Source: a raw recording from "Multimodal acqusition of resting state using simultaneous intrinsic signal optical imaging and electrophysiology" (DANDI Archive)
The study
The sensorimotor cortex of two anaesthetised squirrel monkeys was recorded at rest, over 35 sessions, by optical imaging and a 32-channel linear electrode array at the same time, so that spontaneous blood-related fluctuations can be compared with local neural activity.

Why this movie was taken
It is one recording of the collection, not chosen for what it shows, and may be uneventful. Adult male monkey W, 6 years old; array inserted at a somatosensory site; no stimulus. Label-free widefield imaging at 630 nm; single cells are not resolved. Left panel: still reference photo of surface vessels, contrast-stretched and repeated in every frame. Right panel: reflectance change (dR/R), already processed by the authors and apparently filtered to slow fluctuations; mid-gray is no change, darker usually more deoxygenated hemoglobin, brighter less, an indirect sign of neural activity. Fixed contrast, -0.048% to +0.048%. Harsh black-and-white speckle is likely glare, the electrode or noise. The clip runs 0-159 s (160 frames, 1 s apart), an excerpt of raw frames 452-771 of 1810, averaged in pairs and lightly smoothed; no motion correction was added. Scale not recorded; the view may be rotated or mirrored. Electrode signals are not shown.

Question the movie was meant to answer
Does reflectance over the cortex and its vessels change over time at rest, and if so where, when and with what spatial pattern?

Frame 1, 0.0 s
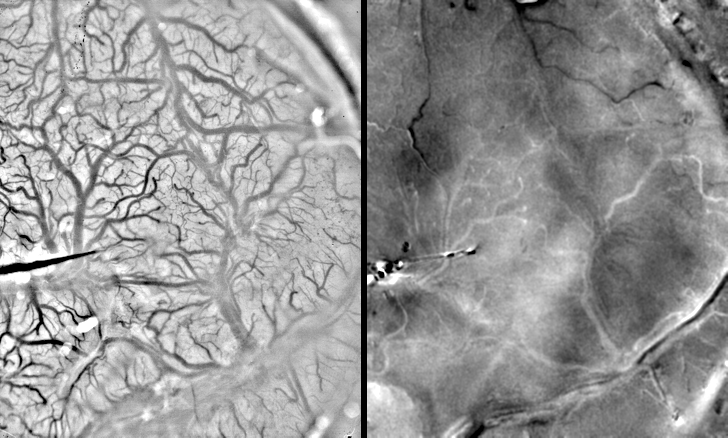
This is the living sensorimotor cortex of an anaesthetised squirrel monkey, seen through its surface vessels. Pial arteries feed penetrating arterioles and a capillary bed too fine to resolve here, and veins collect the blood after neurons and glia have taken up oxygen. At 630 nm deoxygenated hemoglobin absorbs strongly, so the branching trees that stand out in the reference photo are probably mostly veins. Known from other work, local activity raises oxygen use, and arterioles then dilate and deliver more oxygen than is consumed, washing deoxyhemoglobin out of tissue and draining veins. At rest, spontaneous activity, vasomotion and systemic changes in blood pressure or breathing can all drive such fluctuations; the recording asks where and when they occur.

At this moment oxygenation is uneven across the cortex. Tissue between the electrode tip and the large vessel beyond it is brighter, suggesting less deoxyhemoglobin than baseline, and the vessel branches draining toward the electrode are bright too. The territory across that large vessel is darker, as are several vessels far above the electrode, suggesting more deoxyhemoglobin or blood volume there. One frame cannot separate neural from vascular causes, and the sharp paired edges along the largest vessels may partly reflect tissue motion.

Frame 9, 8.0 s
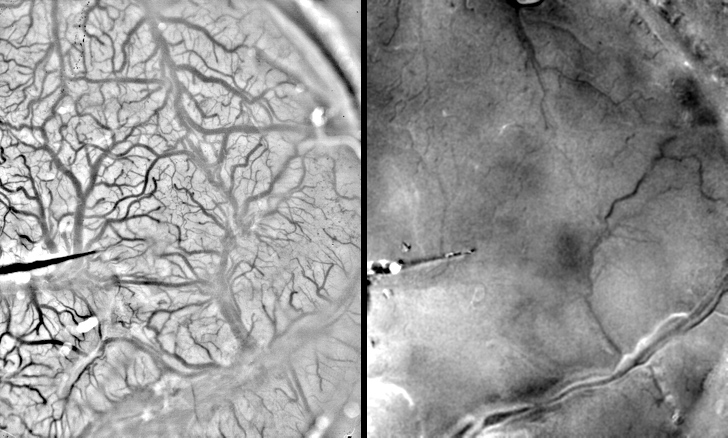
Over these 8 s the cortex redistributes oxygenation regionally. Tissue between the electrode tip and the large vessel loses its brightness, and by 7 s a compact dark patch lies beside that vessel, suggesting more deoxyhemoglobin or blood volume. Meanwhile the territory across the vessel evens out by about 3–4 s, then turns brighter, as does the tissue on the other side of the electrode.

Vessels follow their own timing. Near the electrode the fine branches fade by 4 s while their shared trunk stays bright until about 5 s, as expected if a vein carries its territory's blood downstream with a delay. The branch at the edge of the far territory goes from bright to dark by 4 s while the tissue beside it brightens. It could be a vein lagging its tissue or, perhaps, an artery dilating and delivering oxygen.

The opposite changes in neighbouring territories cannot rule out a global blood pressure or breathing effect. The processed signal keeps every frame's average at the neutral level, so any cortex-wide swing has been removed and some territory must darken whenever another brightens. Known from imaging elsewhere, removing a global signal can create such opposition (PMC4923135). What remains is the regional difference, for which local activity, vasomotion and uneven responses to a systemic change are all possible.

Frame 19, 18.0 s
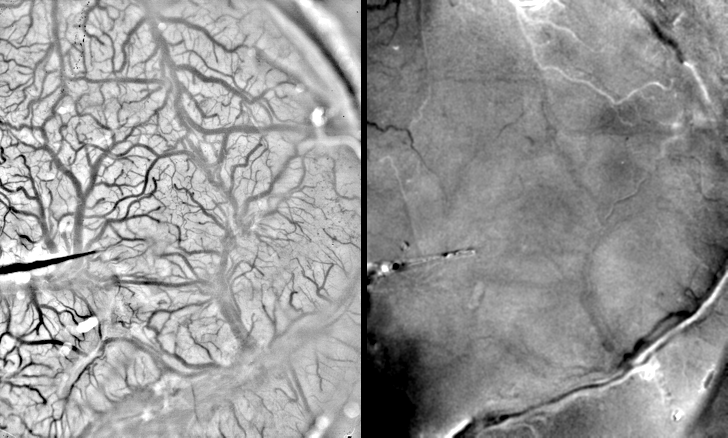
The cortex swings into a new phase, and vessels again keep their own timing. The compact dark patch beside the large vessel persists to about 11 s, then fades by 15 s. The venous trunk draining toward the electrode is darkest around 12–15 s, about 2 s after the tissue upstream of it, and pale again by 18 s, consistent with deoxygenated blood reaching the vein seconds after the tissue.

The branch bordering the far territory is darkest around 10–13 s and still dark at 15 s, while that territory is bright. By 18 s, as the tissue fades, its upper part has become a thin bright line, whereas the lower arc has only lost most of its darkness. The fine branches at the top of the field flip similarly, starting at about 13 s. A dark vessel beside bright tissue favours the artery reading of my earlier note: probably dilation, with more absorbing blood, followed by constriction, as in vasomotion. Diameter is not measured here, however.

Cortex beyond the electrode, bright at 11 s, begins darkening at its far corner by 15 s and is strongly dark by 18 s, suggesting a local rise in deoxyhemoglobin or blood volume; neural activity could contribute.

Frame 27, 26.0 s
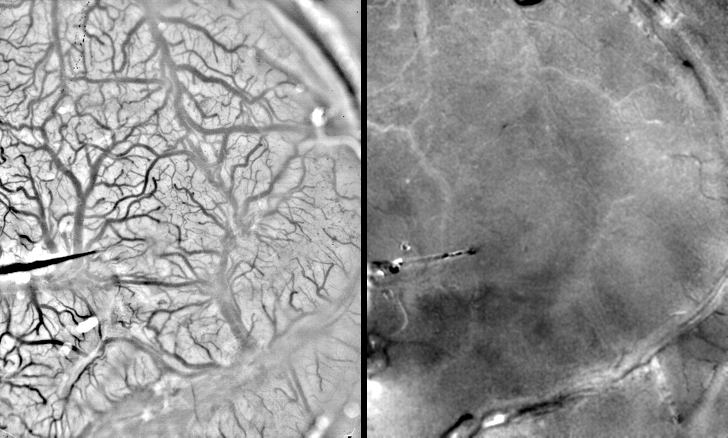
The deoxygenation on the far side of the electrode now moves across the cortex like a wave. The dark zone starts at the corner, reaches the tissue alongside the electrode by 21 s, and by 25–26 s extends toward the large vein. The corner itself recovers from about 22 s and is bright by 25 s, so darkening leads at the front and recovery follows at the rear. This could be travelling vasomotion, which in rats runs along the surface arteries as a wave (PMC12715225), or neighbouring territories peaking in turn; slow waves of neural activity are possible too. The front stops sharply along the vessel band beside the electrode and, at 21–23 s, along a fine vessel, suggesting limits set by vascular supply, though a cortical area border could also contribute.

The upper-left branch, dark at 18 s, turns bright by 25–26 s, while the bright artery-like branch across the field fades. Different vessels therefore reverse at different times. Because the average of each frame is held at neutral, this shows only that they respond unequally; a body-wide pressure swing could still lie beneath it. The dark tissue beside that fading branch brightens by 26 s.

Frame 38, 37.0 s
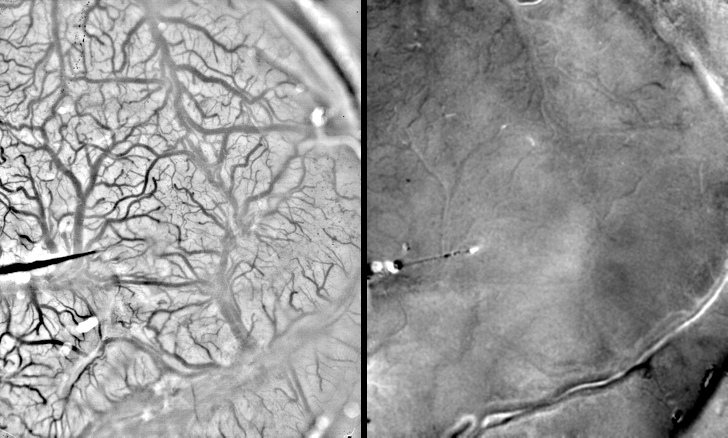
The cortex completes the deoxygenation phase and then flips to the opposite state, close to the regional pattern seen at 0 s. Tissue beyond the electrode and between its tip and the large vein darkens most around 30 s, ending abruptly at that vein, while the far territory is bright. The contrast fades in place through 33 s, is nearly level at 35 s, and is reversed by 37 s. This reversal is more standing than travelling, weakening the wave idea here; neighbouring supply territories oscillating out of step fit better, although temporal filtering can exaggerate rhythmicity and the fixed frame average exaggerates opposition.

The branch bordering the far territory is dark at 30–33 s beside bright tissue, then fades as that tissue darkens. This repeat of its earlier behaviour supports arterial dilation and constriction, probably vasomotion, with a neural drive still possible.

The upper-left branch continues as a line along the electrode-side trunk, and both are brightest together around 30–32 s and fade together by about 37–39 s. Without a delay between them, this episode does not show whether the branch is a tributary of that vein or an artery beside it. The fine embossing of vessels at 33–36 s is mostly slight tissue movement.

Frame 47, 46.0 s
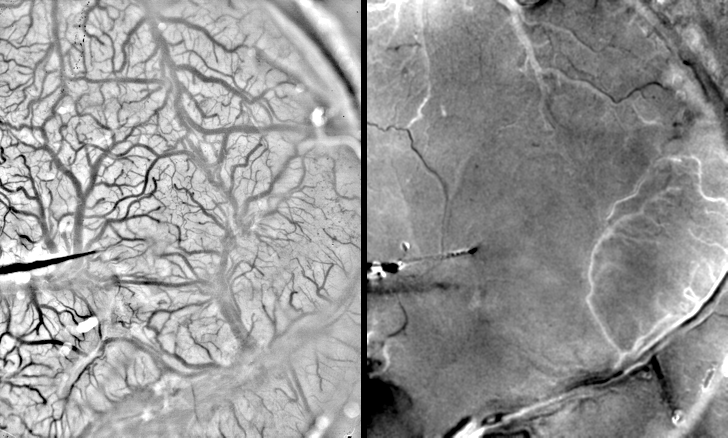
The far territory deoxygenates further and then begins to recover, while the tissue between the electrode tip and the large vessel slowly loses its brightness. The far territory is darkest around 39–42 s. It then recovers from its outer margin inward, leaving a shrinking dark core by 46 s, so this phase is not simply standing. Recovery probably follows local supply routes, although spreading neural activity is also possible.

The branch bordering this territory brightens first near its junction with the large marginal vessel (38–40 s), then along its whole arc, with fine side branches showing by 46 s. The early brightening beside darkening tissue fits arterial constriction. But the branch is brightest while the tissue recovers, which weakens my confident artery reading; oxygenated blood clearing a vein could contribute.

The upper-left branch and the upper line along the trunk near the electrode darken by 42–46 s, while a neighbouring vessel from the top, meeting that branch at a sharp point, brightens. Vessels a short distance apart therefore change in opposite directions relative to the cortical average. That shows locally different vascular states, but not the absence of a shared systemic swing, which this processed signal cannot show.

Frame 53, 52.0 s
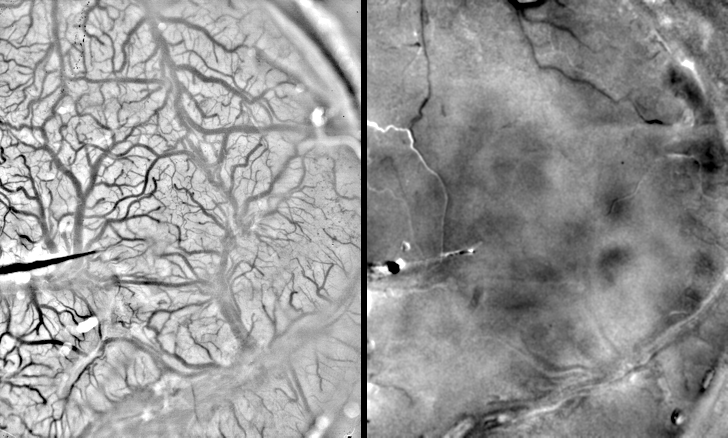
The cortex shifts from broad territorial swings to a finer mosaic of local deoxygenation. From 49 s a compact dark patch forms inside the far territory, near its bordering branch, and a second follows by 50–51 s at the end of a fine vessel. More patches appear between there and the electrode tip and along the territory's outer margin. They deepen in place while the surrounding tissue brightens, so this is not a travelling front.

Known from other work, focal activity can give such spots through early oxygen use or rising local blood volume, so small neural clusters are plausible; penetrating arterioles dilating could look alike, especially where the fine vessel ends.

The bordering branch fades from 49 s and is almost level by 52 s, leaving its artery or vein identity open. The upper-left tributary and electrode trunk flip to bright while the neighbouring top vessel turns dark, again opposite in phase. Cortex beyond the electrode, dark at its corner at 46 s, has brightened.

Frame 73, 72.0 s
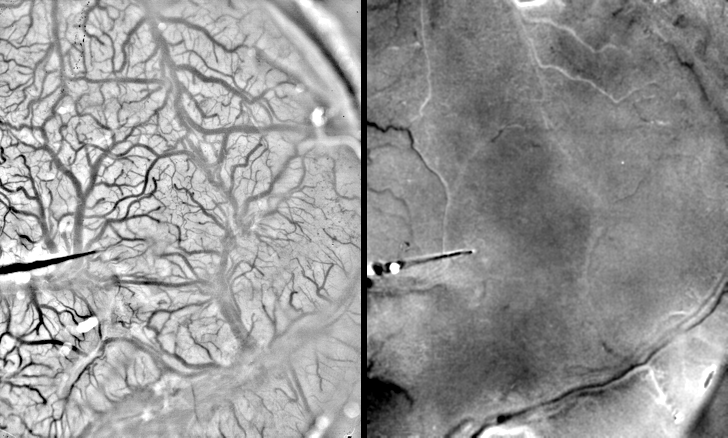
The cortex resolves the mosaic into an ordered vascular sequence, and what I called the bordering branch now shows two adjacent lanes with different timing, which would explain its conflicting behaviour. The patches fade by 59 s. At 55 s a broad, soft-edged band along that course darkens, probably venous blood carrying their deoxyhemoglobin. By 59–62 s a sharp, thin dark line on the far-territory side dominates beside brighter tissue, as expected of a dilating artery. The broad lane then brightens beside that line at 65 s, is brightest around 69 s and has nearly faded by 72 s. Two vessels fit, but two streams of differently oxygenated blood running unmixed in one vein could also do so.

Dilation followed by oxygen-rich venous outflow resembles neurovascular coupling known from other work, so focal neural activity is plausible, but vasomotion could produce the same order.

Meanwhile, tissue around the electrode tip darkens in patches at 60–65 s, and by 72 s a broad dark zone reaches the large vein; the corner beyond the electrode darkens too. The upper-left branch turns dark from its outer end at about 65 s to its bend at about 70 s, while its continuation along the trunk is still bright at 72 s. This ordered spread toward the electrode could be blood flowing down a vein or dilation spreading along an artery.

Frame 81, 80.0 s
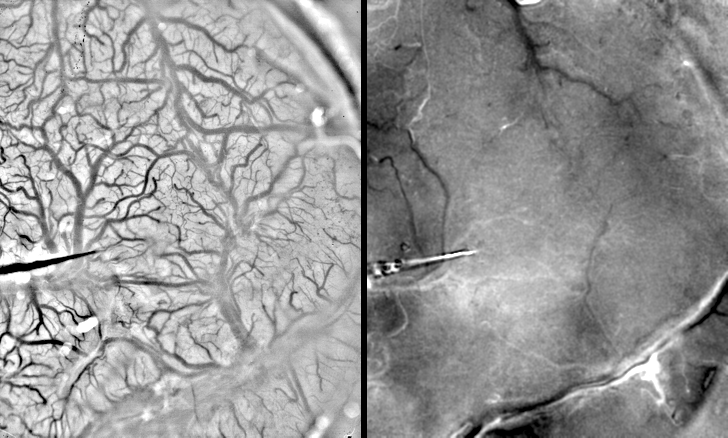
The cortex clears the broad deoxygenated zone and enters a more oxygenated phase. Tissue just beyond the electrode brightens first (75–77 s), then brightness extends past the tip toward the far territory by 80 s, while the dark zone fades.

The thin vessel bordering the far territory turns sharply dark between 73 and 75 s, peaks around 76–77 s and is fading by 80 s. The top vessel also reverses from bright to dark by 75 s. Dark lines beside brightening tissue fit arterial dilation followed by washout of deoxyhemoglobin, and their near-simultaneous onset suggests a shared drive, which could be systemic, vasomotor or widespread neural activity. The electrode shaft's own contrast flips too, so some sharp vessel edges may reflect brain motion.

The darkening of the upper-left branch now completes its passage toward the electrode, reaching the narrow line along the trunk at about 74–75 s, several seconds after the branch's outer end. That line is thinner than the trunk and runs on past the electrode, so it may be an artery carrying a spreading dilation beside the vein; delayed flow down the vein remains possible. By 79–80 s, tissue around that trunk and a patch across the electrode darken, so the next deoxygenation begins locally while the central cortex is still bright.

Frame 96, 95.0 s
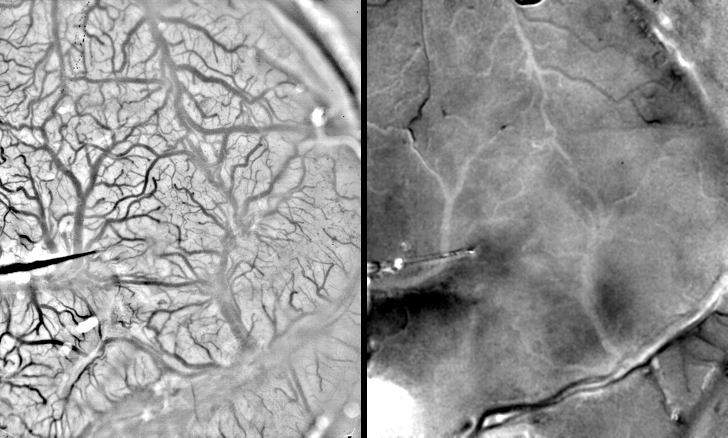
The far territory deoxygenates as its likely artery constricts, then recovers and drains. The thin bordering line flips from dark to bright by 82 s as the enclosed tissue begins to darken. It is sharpest at 85–88 s, when that tissue is darkest, and fades by 90–92 s as the dark zone shrinks. By 95 s a broad, soft bright band follows the same course between residual dark patches, probably venous blood richer in oxygen. This supports two lanes with separate timing; vasomotion fits the constriction, though changing neural demand could contribute.

Thin vessels near the top darken by 88–92 s, out of step with this artery. At 95 s the broad top trunk and the electrode-side venous tree are bright together, suggesting widespread venous washout of the central tissue, which had been bright until then.

The patch across the electrode faded by 88 s without spreading, so it did not start the next broad phase. A new dark band there and tissue around the tip darken between 92 and 95 s, suggesting fresh local deoxygenation or blood filling. The far corner brightens beyond the displayed range from about 90 s, so its change is large but its size cannot be read.

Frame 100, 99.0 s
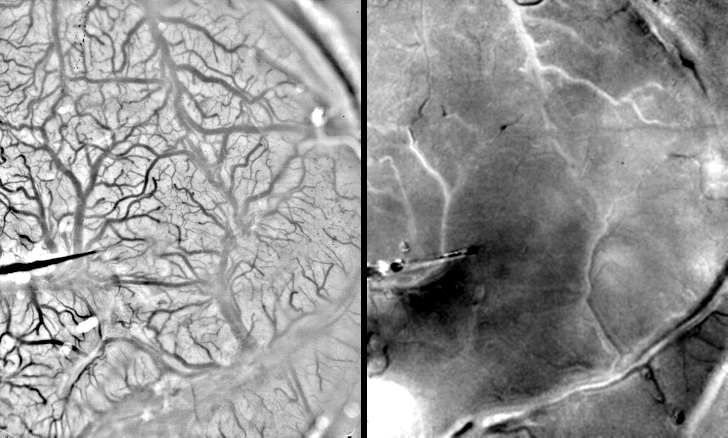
The cortex starts another broad deoxygenation, and the front again passes the electrode. The dark band across the electrode is deepest around 97 s, then recedes from its outer end. Darkening meanwhile spreads from the tip, darkest at about 98 s, through the central cortex, darkest at about 99 s, stopping at the bordering branch. This resembles the leading front and trailing recovery of 21–26 s, so a travelling component recurs; vasomotion or a slow neural wave could drive it.

The far territory does the opposite. Its residual dark patch clears by 98 s, and a bright patch grows beside the branch from 97 s. A thin dark line then emerges along the bright band, as expected of an artery dilating beside a vein carrying oxygen-richer blood. Seeing both together supports the two-vessel reading, although the electrode and marginal vessel also change contrast, so motion may sharpen this pair.

The top side branch flips from dark to bright by 97 s and strengthens, probably constricting while the bordering artery dilates. The two supply vessels are therefore in different states, but since each frame's average is held at neutral, a shared systemic swing beneath them is not excluded.

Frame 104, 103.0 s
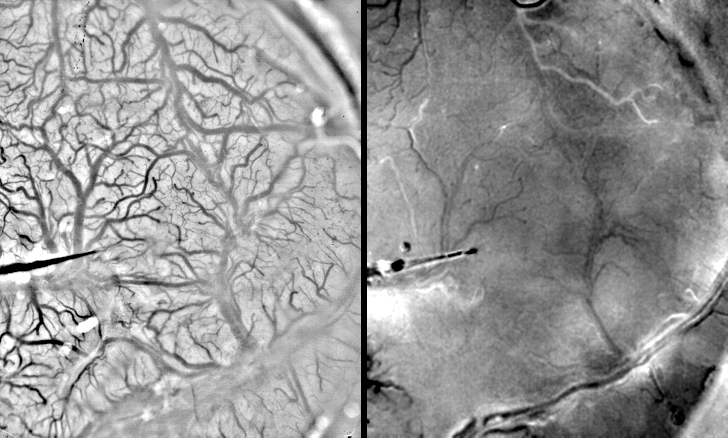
The central cortex recovers from its deoxygenated phase, and the deoxygenated blood now appears in its veins. The dark zone beside the electrode shrinks from 99 s, is nearly gone by 101–102 s, and turns strongly bright along the electrode by 103 s. In the tree draining toward the electrode, fine branches darken at 101 s while the trunk and upper-left branch are still pale; these darken at 102–103 s. That order, periphery before trunk and both after the tissue, is again a venous delay for the tree, although the thin upper-left line may be a separate vessel.

Along the far territory's border, the thin dark line dominates by 101 s, then a broader, soft dark band surrounds it and extends upstream by 103 s. Arterial dilation followed by deoxygenated outflow in the neighbouring vein would fit. The enclosed far tissue was not dark beforehand, so this outflow probably comes from the central cortex and the tissue upstream.

A slender vessel beside the darkening trunk stays bright, so it is probably a different class of vessel or has a separate supply.

The far corner falls from its saturated brightness to gray and reveals fine vessels, so part of that large swing is a changing tissue signal.

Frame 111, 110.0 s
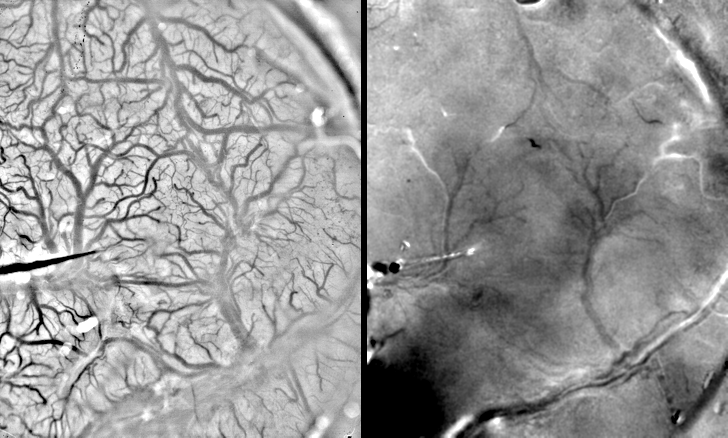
The cortex beyond the electrode starts a new deoxygenation, or blood filling, at its far corner. The dark zone grows from the corner at 104–105 s while tissue beside the electrode is still bright. That brightness is mostly lost between 106 and 108 s, and by 110 s the tissue across the electrode, a patch near the tip and the central cortex are all moderately dark. The start resembles 18–26 s, but these regions darken nearly together, so a travelling front is not clear; neighbouring territories changing in turn, through vasomotion or slow neural activity, could do the same.

The broad band along the border is darkest around 105–108 s, with its upstream tributaries filling in, then softens. This outflow follows the central darkening of 99 s rather than any darkening of the enclosed far territory, which is brightening. A thin vessel joining it from the outer margin turns bright from 106 s, perhaps a constricting artery.

By 109–110 s the upper-left branch is bright, and a pale strip continues along one side of the still-dark trunk. This could be oxygen-richer blood streaming unmixed in the vein, or a separate narrow artery beside it. The electrode and marginal vessel also change contrast around 108 s, so motion may sharpen such edges.

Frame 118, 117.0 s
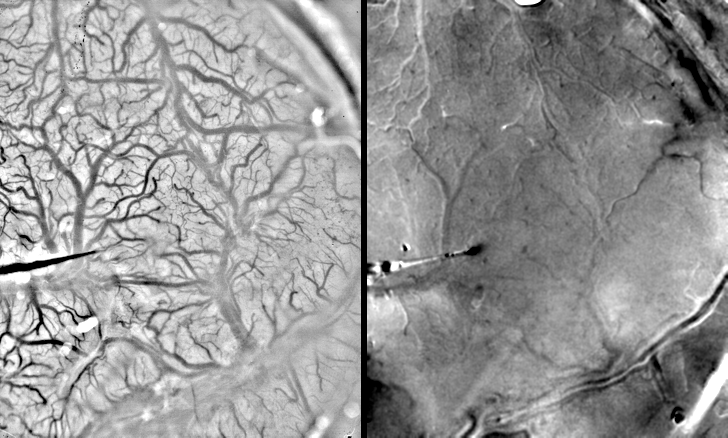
The central cortex clears its deoxygenated blood, and the new deoxygenation beyond the electrode stays weak and does not spread as a front. Central tissue and tissue across the electrode are mildly darkest together at about 111 s, less than half as dark in the centre as at 30 s. The corner dark zone retreats from about 114 s and is a small remnant by 117 s, and the patch near the tip fades in place. A small dark cluster among the bordering vein's tributaries is deepest around 111–112 s and is gone by 116–117 s, probably local oxygen use or blood filling. The vein then fades almost to level. On the electrode side, fine branches pale before their trunk, again the venous order.

The thin vessel from the outer margin fades by 114 s and turns sharply dark by 116–117 s, while the far territory beside it is bright. This would fit an artery passing from constriction to dilation, probably vasomotion. However, the electrode tip also flips contrast between 112 and 114 s, so motion may sharpen that line and the paired vessel edges near the top.

Tissue at the top darkens from 114 s while vessels to its left brighten, so vascular states still differ between regions, over and above any cortex-wide change that this signal hides.

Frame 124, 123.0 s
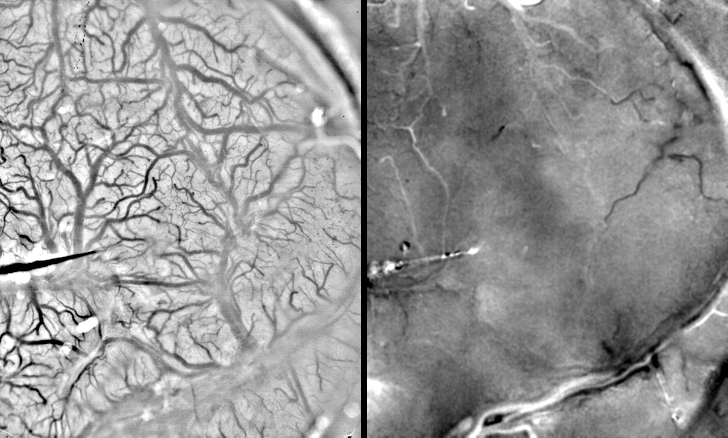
The cortex splits into neighbouring supply domains again. From 119 s a diagonal zone between the electrode tip and the top of the field deoxygenates or fills with blood, deepening in place through 123 s. It stops along the bordering vessel, while tissue across that vessel brightens and the thin vessel from the outer margin stays sharply dark. Sustained arterial dilation with washout of deoxyhemoglobin would fit there, driven by vasomotion or local activity.

In the far territory, the bright patch fades by about 120 s. Short vessels darken where they meet the large marginal vessel, and the darkening has spread softly into nearby tissue by 122–123 s, probably local blood filling or deoxygenation. The corner beyond the electrode turns bright.

The upper-left branch and trunk now carry one narrow bright line, much thinner than the trunk. This favours an artery running beside the vein, although an oxygen-richer stream within the vein is not excluded. The electrode tip also flips to bright by 122 s, so motion may sharpen these lines.

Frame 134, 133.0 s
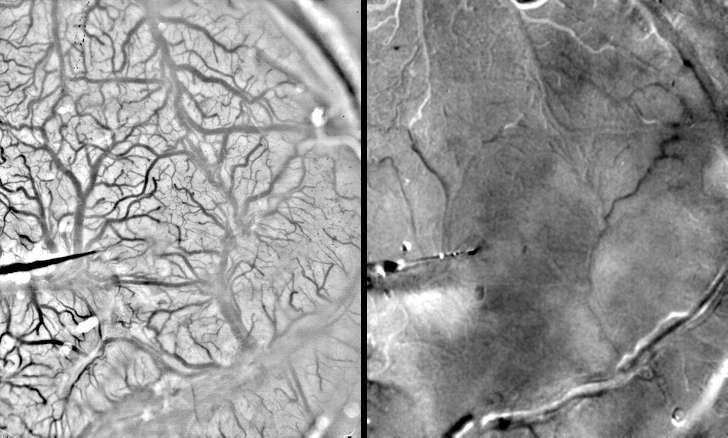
The cortex concentrates its oxygenation into one small domain beside the electrode while the central cortex deoxygenates or fills with blood. Brightness surrounds the tip at 125–128 s, then withdraws to the tissue across the electrode and intensifies there by 133 s, while the diagonal dark zone extends past the tip. A branch in that domain is sharply dark at 125–126 s and fades by 130 s, just before the tissue brightens most. Arterial dilation followed by washout would fit, driven by local activity or vasomotion.

The thin line beside the electrode-side trunk and the upper-left line reverse from bright to dark almost together, at 129–131 s, and both are darkest around 133 s, while the vessel above stays bright. Within about a second there is no clear direction of spread; a single vessel changing calibre along its length would fit, and the trunk's broader darkening probably adds venous outflow. Around the bright far territory, the bordering course darkens broadly by 130–131 s, then narrows; the darkening near the marginal vessel clears.

The tip also flips contrast, so motion may sharpen these vessel lines.

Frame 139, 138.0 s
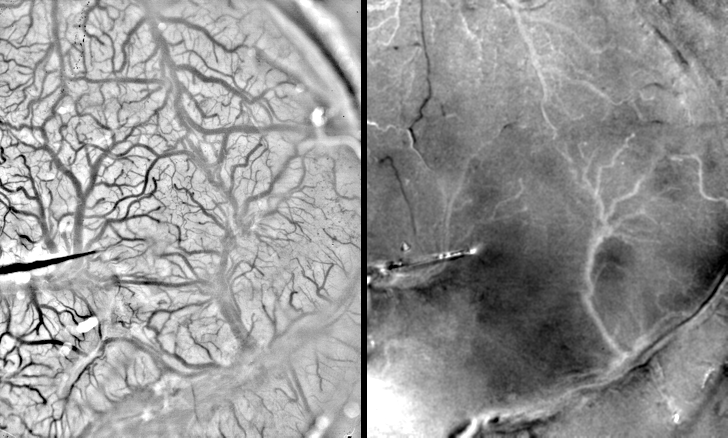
The cortex changes its vessels along the far territory's border while that territory and the central cortex lose oxygenation or fill with blood. The thin dark line from the outer margin fades by 135–136 s, then a broad bright band appears along the border and strengthens through 138 s. Its tributaries converge into one trunk running to the large marginal vessel, as in a venous tree, so it may carry oxygen-rich blood from tissue that was bright seconds earlier. But its thin part brightens just as the enclosed tissue darkens, as at 85–88 s, so arterial constriction along the same course fits too, and both may occur. A dark patch forms inside the territory from 137 s.

The upper-left dark line fades as the vessel above it turns from bright to dark by 137–138 s. The two meet but keep opposite states, so they are probably separate supply lines reversing in turn; motion may sharpen the line. The electrode-side trunk and its fine branches pale from 136 s, perhaps venous washout.

Across the electrode, the bright domain fades by 137 s while the far corner brightens intensely. The straight edge below the tip may be an imaging artefact rather than a supply border.

